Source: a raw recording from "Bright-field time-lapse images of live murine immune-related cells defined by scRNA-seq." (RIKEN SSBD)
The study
The depositors filmed single live mouse cells in bright field, then isolated each with an automated cell picker and assigned its type by single-cell RNA sequencing. One set covers three cell lines (T cell, leukemia, hematopoietic progenitor); the other covers primary peripheral blood mononuclear cells (CD4+ T, CD8+ T and B cells).

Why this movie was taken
It is one of many recordings pairing a cell's appearance over time with its sequenced type; it was not chosen for any event. The cell is a primary blood CD8+ T cell. No treatment, stimulus or control is recorded; medium, temperature and substrate are unknown. Greyscale transmitted light, one focal plane, 20x objective (Nikon Ti2-E); there is no reporter, and brightness is optical contrast that depends on focus. 30 frames, 1 min apart, 0 to 29 min. The single panel is a 32 x 32 µm crop, enlarged 4x (bicubic) from 100 x 100 px, so fine detail is limited (0.08 µm per pixel as shown), with fixed contrast and no frames dropped or averaged. The crop appears to be re-centred on the cell in each frame (inferred), so travel cannot be read from position, and neighbours or debris may shift. Any other cell in view is of unknown type.

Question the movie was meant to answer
What do the shape, outline and bright-field texture of this cell look like over 29 minutes, and do they change?

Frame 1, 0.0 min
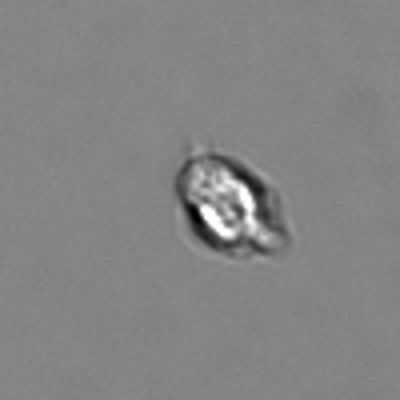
This is a single CD8+ T cell from mouse blood, a small lymphocyte whose nucleus normally fills most of its volume, leaving a thin rim of cytoplasm. Beneath its membrane lies a cortex of actin and myosin II. In other work, balanced cortical tension keeps resting T cells round, whereas local actin assembly at one end and myosin contraction at the other polarise them into a leading edge and a narrow rear projection, the uropod. With no recorded stimulus, the movie asks only whether this cell holds its shape and texture over 29 minutes.

The cell is already polarised at the start. An ovoid body, roughly 8 by 6 µm, narrows at one end into a stubby, blunt projection of 2–3 µm, while the opposite end is smoothly rounded apart from a faint, fine wisp at its margin. The projection could be a uropod, a protrusion pushed out by actin, or a bleb; one frame cannot separate these, nor say which end leads. A continuous outline suggests an intact surface. The mottled interior probably combines nucleus and organelles, but focus-dependent contrast cannot assign them. Whether the projection persists, retracts or moves around the cell should show how active the cortex is.

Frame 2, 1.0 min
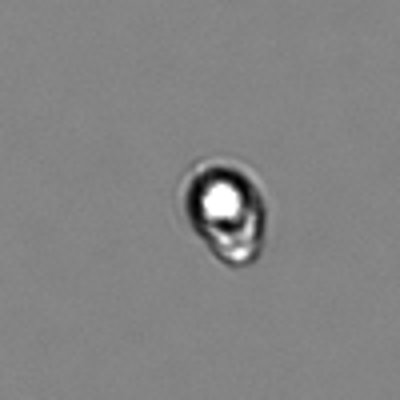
Within a minute the T cell has drawn itself into a shorter, more compact form while staying polarised, so its cortex is probably remodelling quickly. Its full length falls from about 11 to 8.5 µm. The narrow projection has given way to a broad, rounded cap that joins the body with little neck, and the fine wisp at the opposite end is no longer distinct. Myosin contraction could pull the projection in and round up the body, pressing cytoplasm and organelles into the cap; a uropod shortening or a wide bleb would both fit.

The body now acts as a strong lens, with one bright centre replacing the mottled interior, as expected if it has become thicker and rounder, probably around the nucleus. A focus shift or the cell tipping could produce part of this. The cap also points in a somewhat different direction, so whether it is the old projection or a new one is unresolved.

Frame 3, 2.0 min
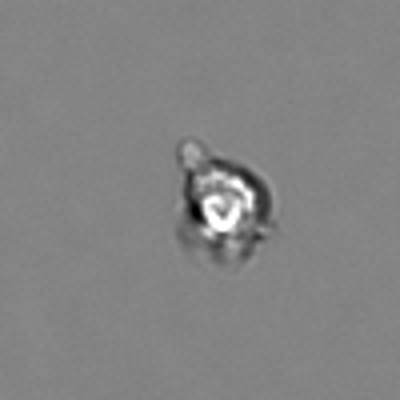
The T cell has swapped its smooth, compact outline for protrusions at two opposite ends, so its cortex is being reorganised within a minute rather than settling into a resting sphere. Where the broad cap was, faint, ragged lobes now fan out, with a small spike on the flank. Their low contrast suggests thin cytoplasm, probably sheets or ruffles pushed out by branched actin, although parts of the cell lying out of focus could look similar. At the other end, a rounded knob about 2 µm across now stands on a narrow base.

In crawling T cells, a thin ruffling front and a knob-like uropod lie opposite each other, and this layout fits that. The knob could instead be a bleb, where membrane lifts off the cortex under myosin-driven pressure, and early injury is not excluded. The single bright centre has broken into curved patches, consistent with a less spherical body or rearranged contents, but rotation or focus would also change it.

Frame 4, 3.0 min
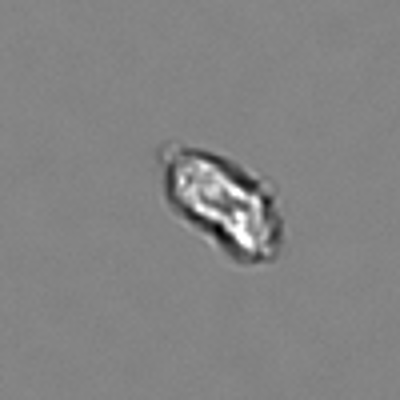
The T cell has stretched into an elongated form, about 13 µm long including a small bump at its tip and just under 7 µm wide, so its polarity is strengthening along roughly the axis joining the earlier knob and lobes. Its interior texture now runs lengthwise and reaches close to the end where the ragged lobes were, which has a more defined edge. Probably actin pushed that end out while cortical contraction along the flanks squeezed nucleus and cytoplasm into it. A shallow indentation on one flank could be a contractile waist, as seen in other amoeboid T cells. Alternatively, a cell standing partly upright at 2 min has tipped flat, which would also sharpen its outline.

The knob has shrunk to a faint bump of about 1 µm at the opposite end, and a similar small bump sits on the flank. Such rapid shrinkage fits a retracting bleb better than a stable uropod, though a shortening uropod remains possible. The continuous outline gives no sign of rupture.

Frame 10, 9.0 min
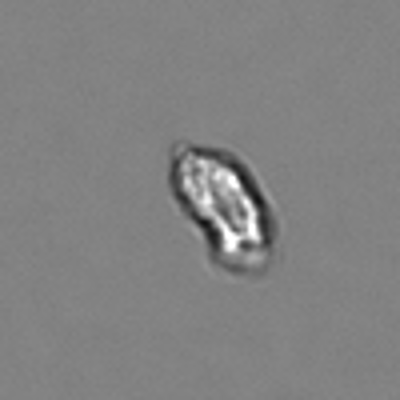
The T cell alternates between compact and stretched forms, and its axis swings and then returns, so it seems to polarise repeatedly rather than settle. It is still elongated at 4 min but at 5 min has drawn in to about 9 by 7.5 µm, its most compact form of this interval, with faint lobes fanning from one end. At 6 min it is still nearly round and carries small lobes; at 7 min a ragged cluster of them stands out and the long axis has turned by roughly 40°. By 8 min the axis is back and the cell is about 14 µm long, shortening to about 13 µm at 9 min. Actin-driven protrusion followed by myosin contraction could produce this, though tipping may add to the apparent rounding and turning.

At 9 min the formerly lobed end carries a smooth, low-contrast cap. The mottled interior stops short of it, suggesting thin cytoplasm with few organelles, as in a T cell's leading edge. The opposite bump is visible at 4 and 5 min, is lost at 7 min, draws out into a narrow tail at 8 min and is small again at 9 min. Because a projection keeps appearing there, a uropod that lengthens and shortens now seems more likely than the bleb I favoured at 3 min. Whether the cell is travelling cannot be read here.

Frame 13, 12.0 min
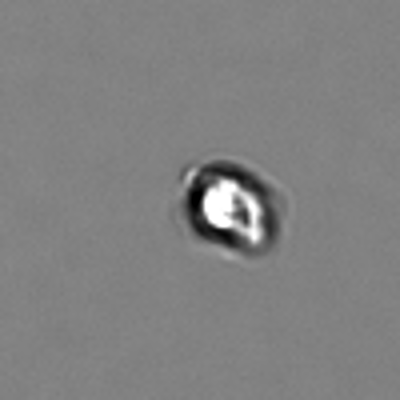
The T cell goes through another round of protrusion and withdrawal with its axis largely kept, so the two ends probably differ in how their cortex is organised. The smooth cap of 9 min gives way at 10 min to several lobes, one a finger about 3 µm long. By 11 min one rounded lobe and a thin lip remain, and by 12 min the cell is compact, about 9 by 6.5 µm. Branched actin could push out such lobes and myosin tension then draw them in, but the rounded outline of the 11 min lobe also fits a bleb, so my reading of ruffling sheets at this end is less secure.

At the opposite end, a knob swells to about 2 µm at 10 min, merges into a tapered end at 11 min, and is a small bump at 12 min. This recurrence fits a uropod, perhaps one that blebs.

The intense centre resembles 1 min, suggesting a thicker, rounder body, although tipping or defocus may contribute and could hide thin lobes. The cell recovers its outline each time, which argues against progressive injury.

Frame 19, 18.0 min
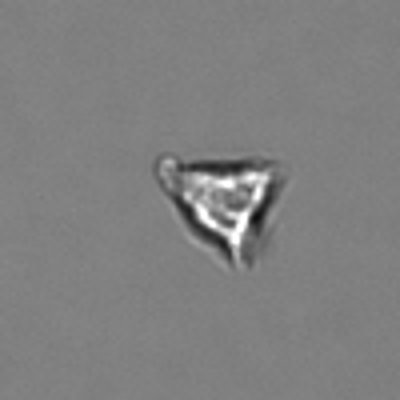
The T cell rebuilds most of its outline from minute to minute while a small knob keeps returning near one pole. At 13 min a broad wedge-shaped lobe juts from the flank close to the knob, with a deep notch between it and the rest of the body, so protrusion is not confined to the opposite end. The wedge has gone by 14 min, when low-contrast caps sit at both ends and the knob cannot be made out. By 15 min the knob is back on a cell about 13 µm long, with a round lobe about 2 µm across at the far end. The cell shortens by 16 min, then at 17 min spreads a broad, low-contrast fan about 3 µm deep from that far end. The fan looks like a thin actin-driven sheet, which restores some confidence in the ruffling front I doubted at 12 min; the round lobe could still be a bleb, so both modes may operate.

By 18 min the cell is triangular, with the knob at one corner and the other two drawn out, so the single axis has broken down. Possibly the front has split into two competing protrusions, with the cortex pulled taut between them; attachment at the corners would also fit, but adhesion is not shown. The knob, small at 17 min, is now about 2 by 3 µm. Its repeated return near one pole supports a uropod there, although the lobe beside it at 13 min and its absence at 14 min show that this pole is remodelled too.

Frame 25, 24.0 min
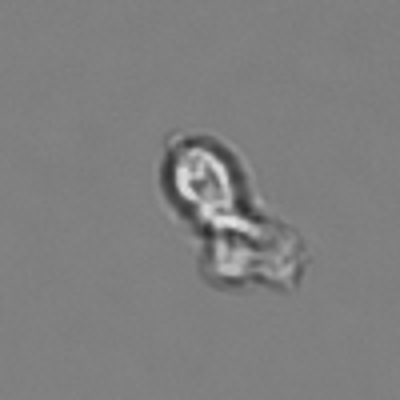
The T cell passes through one more compaction and then puts out its largest front so far. It is already back on one axis at 19 min, about 12 µm long with the knob at one end and small bumps at the other, so the triangular shape was a breakdown of polarity lasting about a minute. At 20 min it draws in to about 9 by 7.5 µm and the knob is not distinct. At 21 min it is elongated again, with a compact, bright bead at the end opposite a blunt pole. By 22 min a faint sheet about 5 µm long extends beyond the bead from a bent, wedge-shaped body. The protrusion is still there at 23 and 24 min, when the cell spans about 16 µm and its projected area is about 40% above its earlier average.

Such a broad, thin protrusion fits a branched-actin lamella better than a round bleb, and the larger area suggests that the cell is beginning to spread. By 24 min the sheet carries ridges and brighter patches, probably ruffles, folds or cytoplasm moving in, though focus could add contrast. The compact body, joined to it by a narrower neck, probably still holds the nucleus. Amoeboid leukocytes usually carry the nucleus forward (PMC12307229), so here the front may have run ahead of it. The knob is again a roughly 1 µm bump at the opposite pole from 22 min, supporting a uropod there.

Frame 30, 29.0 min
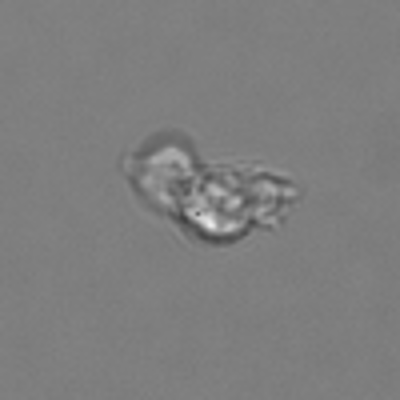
The T cell keeps its large front and now seems to shift its contents into it, so this protrusion is more than a passing ruffle. At 25 min the cell is a straight cylinder with a textured front; at 26 and 27 min a narrow neck divides a compact rear from a front with ragged edges and growing texture. At 27 min the rear is bright-centred within a broad dark rim, as in the compact forms, probably because it is rounded and stands taller than the front. Between 27 and 28 min the rear abruptly loses contrast while the region ahead of the neck becomes the thicker-looking part, and at 29 min a bright, well-outlined bulge sits mid-cell, with finger-like lobes ahead of it. Myosin squeezing the rear may have driven cytoplasm, and possibly the nucleus, through the neck. The rear lifting out of focus could also explain the fading, and without a nuclear label the nucleus cannot be placed.

The rear knob is unclear at 27 min but returns as a faint bump, consistent with a lasting uropod pole. Unlike its repeated compactions up to 20 min, the cell stays about 14–15 µm long. Its projected area also stays above its earlier average while its overall contrast falls to about half, which fits a cell flattening onto the surface, though adhesion is not shown and a focus change could contribute. There is no visible sign of rupture.

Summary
A T cell's shape depends on its actin–myosin cortex: actin assembly pushes the membrane out, and myosin tension draws the cell in and can hold a rear uropod. This unlabelled movie shows only the resulting shapes, so those molecular roles are inferred. The CD8+ T cell starts polarised (0 min), compacts at 1 min, then puts out ragged lobes opposite a knob at 2 min. Until 20 min it alternates between compact forms (5–6, 12, 16, 20 min) and stretched ones (3–4, 8–9, 15, 19 min), with lobes, caps or fans mostly at one end and a knob or tail at the other. The pattern is interrupted by a wedge from the flank near the knob at 13 min and a triangular shape at 18 min, probably as competing protrusions pull on the cortex; one axis is back at 19 min. From 22 min a broad, thin front forms and persists, projected area rises by up to about 40%, and overall contrast later falls to about half, as expected if the cell flattens and spreads. By 29 min the cell is about 14 µm long, with a faded rear, a well-outlined middle bulge and finger-like lobes ahead, possibly because its contents moved forward.

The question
The movie answers this clearly for shape and outline, and partly for texture. The cell changes throughout: it is ovoid with a stub at 0 min, rounded with a knob and lobes at 2 min, elongated with a smooth cap at 9 min, triangular at 18 min, and long and segmented at 29 min. Its outline can be smooth or ragged, with no visible rupture. Its texture shifts between mottled, a single bright centre (1, 12 min) and a lower-contrast, segmented pattern (26–29 min), but focus, tipping and thickness also alter contrast, so organelles and nucleus cannot be assigned. Other T cells in this set, CD4+ as well as CD8+, also alternate between rounded and protruding forms, so the cycling is not peculiar to this cell or evidently to CD8+ cells; a few recordings cannot show how typical it is. Re-centring hides travel.

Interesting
1. A knob or bump is visible near one pole in most frames, though not at 1, 7, 14, 20 or 21 min, while the opposite side is rebuilt. This could be a lasting uropod that blebs; I am moderately sure, since rotation could confuse the poles. In other T cells the uropod concentrates CD44 and ERM proteins, and its stability depends on Rho/ROCK signalling and microtubules (PMC2808253). Labelling these with myosin II, and inhibiting ROCK, would test it.

2. The cell shifts from cycles of protrusion and compaction, the last at 20 min, to a front that persists from 22 min with a larger area and lower contrast. It may have attached and begun to spread, or polarity may have stabilised in response to handling or light. In other work, naive human CD4+ T cells adhere to ICAM-1 only intermittently and polarise even without adhesion (PMC10562802). Another CD8+ cell in this set also puts out a thin lobe and then loses contrast as its texture appears in that lobe. I am fairly sure of the shape change but not its cause. Interference reflection imaging with an actin reporter, on adhesive and non-adhesive surfaces and at varied light doses, would separate these.

3. Between 27 and 28 min the rear fades as the region ahead of the neck thickens. The nucleus may have squeezed through the neck, but my confidence is low because the rear could have left focus. A live nuclear dye with z-stacks every few seconds would decide.

